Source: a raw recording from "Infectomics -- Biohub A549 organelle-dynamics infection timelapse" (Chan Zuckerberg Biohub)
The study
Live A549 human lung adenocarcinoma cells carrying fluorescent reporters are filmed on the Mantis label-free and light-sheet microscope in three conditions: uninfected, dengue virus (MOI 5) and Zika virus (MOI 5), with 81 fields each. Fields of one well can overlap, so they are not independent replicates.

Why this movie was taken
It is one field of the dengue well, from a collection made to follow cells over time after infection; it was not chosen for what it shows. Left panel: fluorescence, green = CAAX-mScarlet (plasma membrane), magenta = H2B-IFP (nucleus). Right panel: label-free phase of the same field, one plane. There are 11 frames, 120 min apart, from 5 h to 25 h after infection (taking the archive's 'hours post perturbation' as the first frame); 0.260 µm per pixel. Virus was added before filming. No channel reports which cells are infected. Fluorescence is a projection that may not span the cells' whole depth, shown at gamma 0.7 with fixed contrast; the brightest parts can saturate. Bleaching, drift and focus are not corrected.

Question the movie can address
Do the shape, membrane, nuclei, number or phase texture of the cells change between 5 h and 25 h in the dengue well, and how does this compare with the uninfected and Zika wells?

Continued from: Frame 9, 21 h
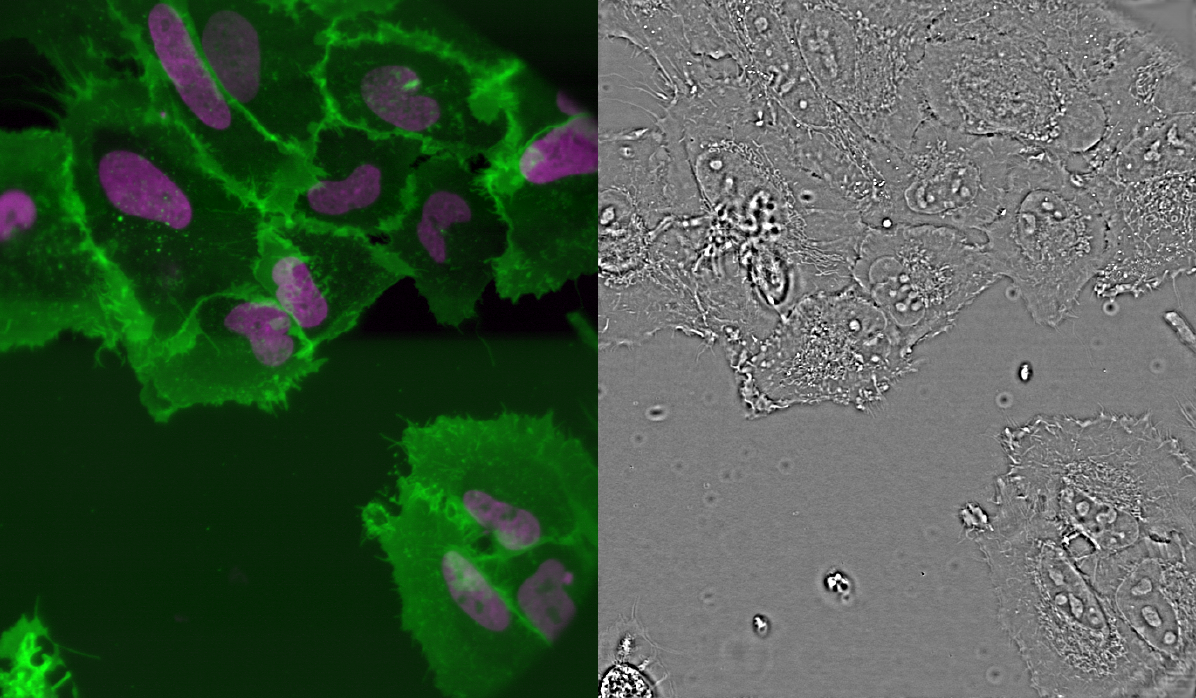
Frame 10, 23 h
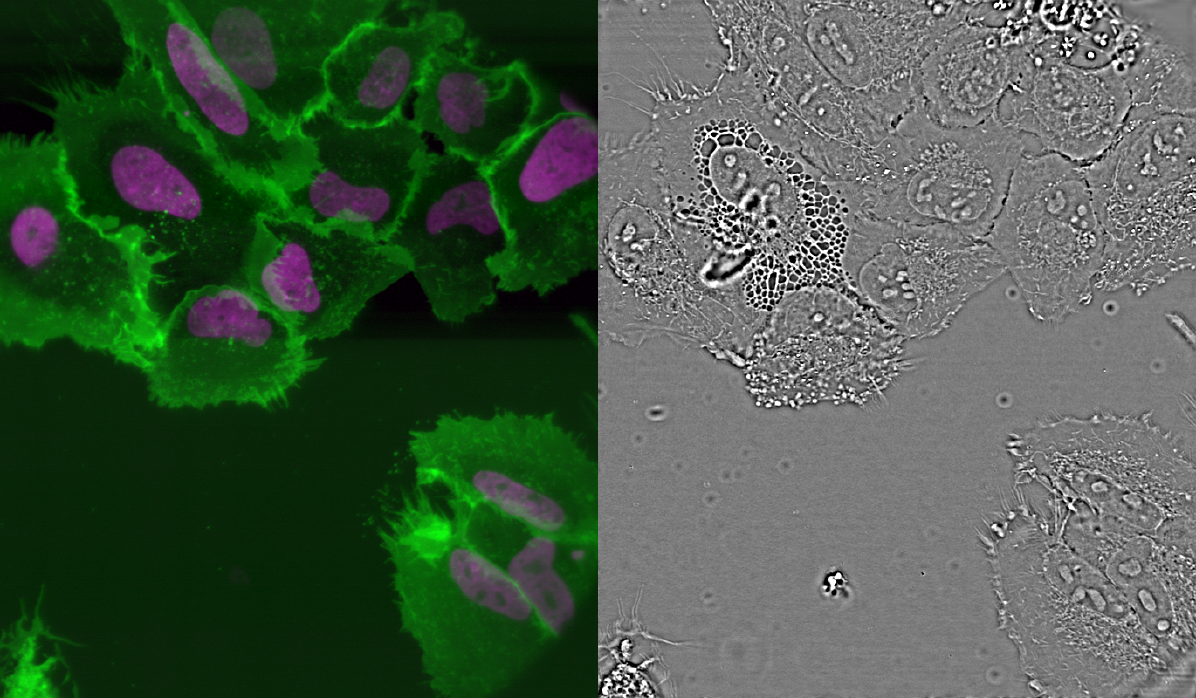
The epithelial cell beneath the refractile remnants has vacuolated massively: within two hours its cytoplasm has become a foam of closely packed, phase-defined compartments, mostly 1–3 µm across, that surrounds but spares the nucleus. It is probably alive, with smooth, uncondensed H2B, nucleoli and spread contacts. The vacuole boundaries do not carry obvious CAAX, which gives no support to a plasma-membrane origin, though limited depth coverage or CAAX loss from internalised membrane could hide one. Swollen ER or endolysosomes are possible. Flaviviruses remodel ER, and extensive ER-derived vacuoles are described in Zika-infected cells (PMC6971992). Processing a dead neighbour's remains is a weaker explanation, because a cell in an overlapping field of this well is equally foamy now with no remnants on it. Adjacent cells here show no such foam, and none appears in three uninfected fields at this time.

Near the upper edge, one large nucleus has given way to two smaller ones in neighbouring cells separated by CAAX-bright membrane, so that cell probably divided, though no mitotic stage was caught. Refractile material newly overlying that area may be a dying cell or debris. The lower-left cell remains clumped.

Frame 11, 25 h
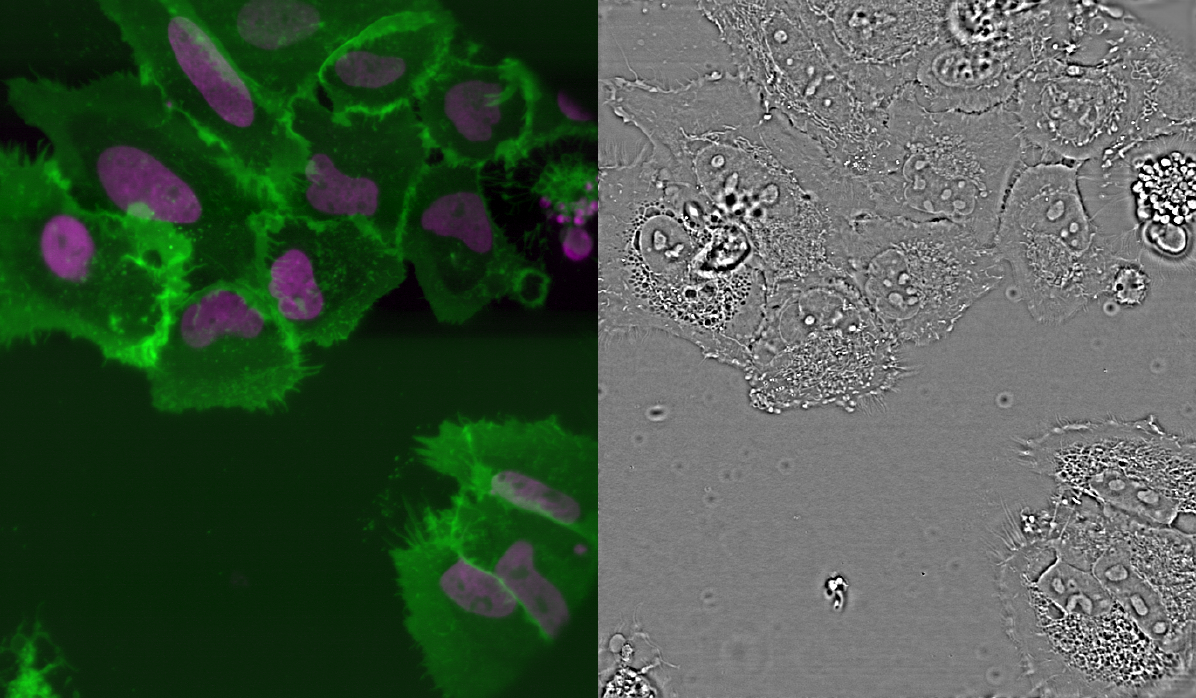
The foamy vacuolation is reversible and no longer confined to one cell. The cell that was packed with vacuoles at 23 h has lost most of them, while keeping a smooth nucleus; the foamy cell in the overlapping field has cleared over the same interval, so a change of phase plane is an unlikely explanation. Foam now fills cytoplasm in the left neighbour of the first cell and at least two cells of the separate island, again with uncondensed H2B. The island cells are not beneath the remnants, so clearing a dead neighbour cannot readily explain all of it. Three uninfected fields show no packed foam at 25 h, and one Zika field shows only a few large vacuoles, in a cell beside a dying one. That favours a link to the dengue well over general culture or imaging stress, but it is one well, and swollen endolysosomes or ER remain candidates.

The right neighbour, now at the field's right edge, has died, very probably by apoptosis: its smooth nucleus has broken into H2B-positive beads, its body into refractile blebs, and CAAX retraction fibres span its old footprint. A CAAX-ringed body beside it may be a shed fragment. It showed no obvious foam at 23 h, so vacuolation need not precede death.

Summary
These A549 cells form a motile epithelial sheet: adhesions and protrusions reshape its margin, division adds cells, and neighbours cover the ground that dying cells leave. From 5 to 9 h, cells exchanged ruffles, spread lamellae and contacts. The leading cell contracted around condensed chromatin at 11 h and was two spread interphase cells at 13 h. The cell behind it formed a metaphase-like plate at 19 h and was two respread cells by 21 h. Both left CAAX-labelled retraction fibres, which probably guided respreading. The separate cell (by 19 h) and an upper-edge cell (by 23 h) very probably divided too.

The left neighbour blebbed and its chromatin compacted at 15 h, very likely apoptosis; surrounding epithelium nearly sealed the gap by 19 h. A lower-left cell contracted at 17 h and never recovered, and the right neighbour fragmented by 25 h. From 23 h, foamy vacuoles filled one attached cell; by 25 h that cell had largely cleared while others had filled. Division, death and vacuolation therefore coexisted, in cells whose infection status is unknown.

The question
The cells do change, and a limited comparison with the other wells is possible. Late phase texture differs most: packed foam is absent through 21 h here and present at 23 and 25 h, and also appears in an overlapping field of the same well. Three uninfected fields show none at 23 or 25 h; one Zika field shows only a few large vacuoles. Blebbing death with condensed H2B occurs here and in the Zika field, but no clear case was found in the uninfected fields. Nuclei here barely increase (about 13 to 14) despite several divisions, with three deaths and traffic across the field edges. Approximate automated counts rise from 13 to 30 and 9 to 26 in two sparse uninfected fields, stay near 26 in a crowded one, and go from 17 to 25 in the Zika field. Migration and starting density affect these numbers.

Shape and membrane changes are mostly motility and division. Lobed nuclei also occur in uninfected cells. H2B dims in every well, with a drop between the first two frames, so most of it is probably bleaching rather than infection. With one well per condition and no infection marker, the foam and death are associated with the dengue well, not shown to be caused by dengue.

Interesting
1. Vacuolation was asynchronous and largely reversed within two hours (23–25 h) in one cell here and another in the overlapping field, with nuclei intact. It could be swollen endolysosomes or ER. I am confident of the foam and its clearance, and unsure of its cause; its absence from three uninfected fields makes general imaging stress less likely. Test: ER and LAMP1 reporters, dextran loading and dengue antigen staining, scored across replicate wells.

2. Several indented nuclei carry a CAAX-bright patch at or over the notch (for example 15 and 21 h). Golgi or recycling endosomes near the centrosome may press into the nucleus, or a surface fold may simply overlap it. CAAX-bright patches over nuclei occur in uninfected fields too, so this is probably not a dengue effect. Test: z-stacks with Golgi, centrosome and lamin markers, and microtubule depolymerisation.

3. Refractile remnants of the cell that died at 15 h apparently stayed on the sheet until 25 h, and one body kept a faint H2B signal to 21 h, suggesting slow clearance. Continuity is likely, but engulfment is unknown. Test: pH-sensitive labelling of dead cells, 3D imaging and faster sampling.

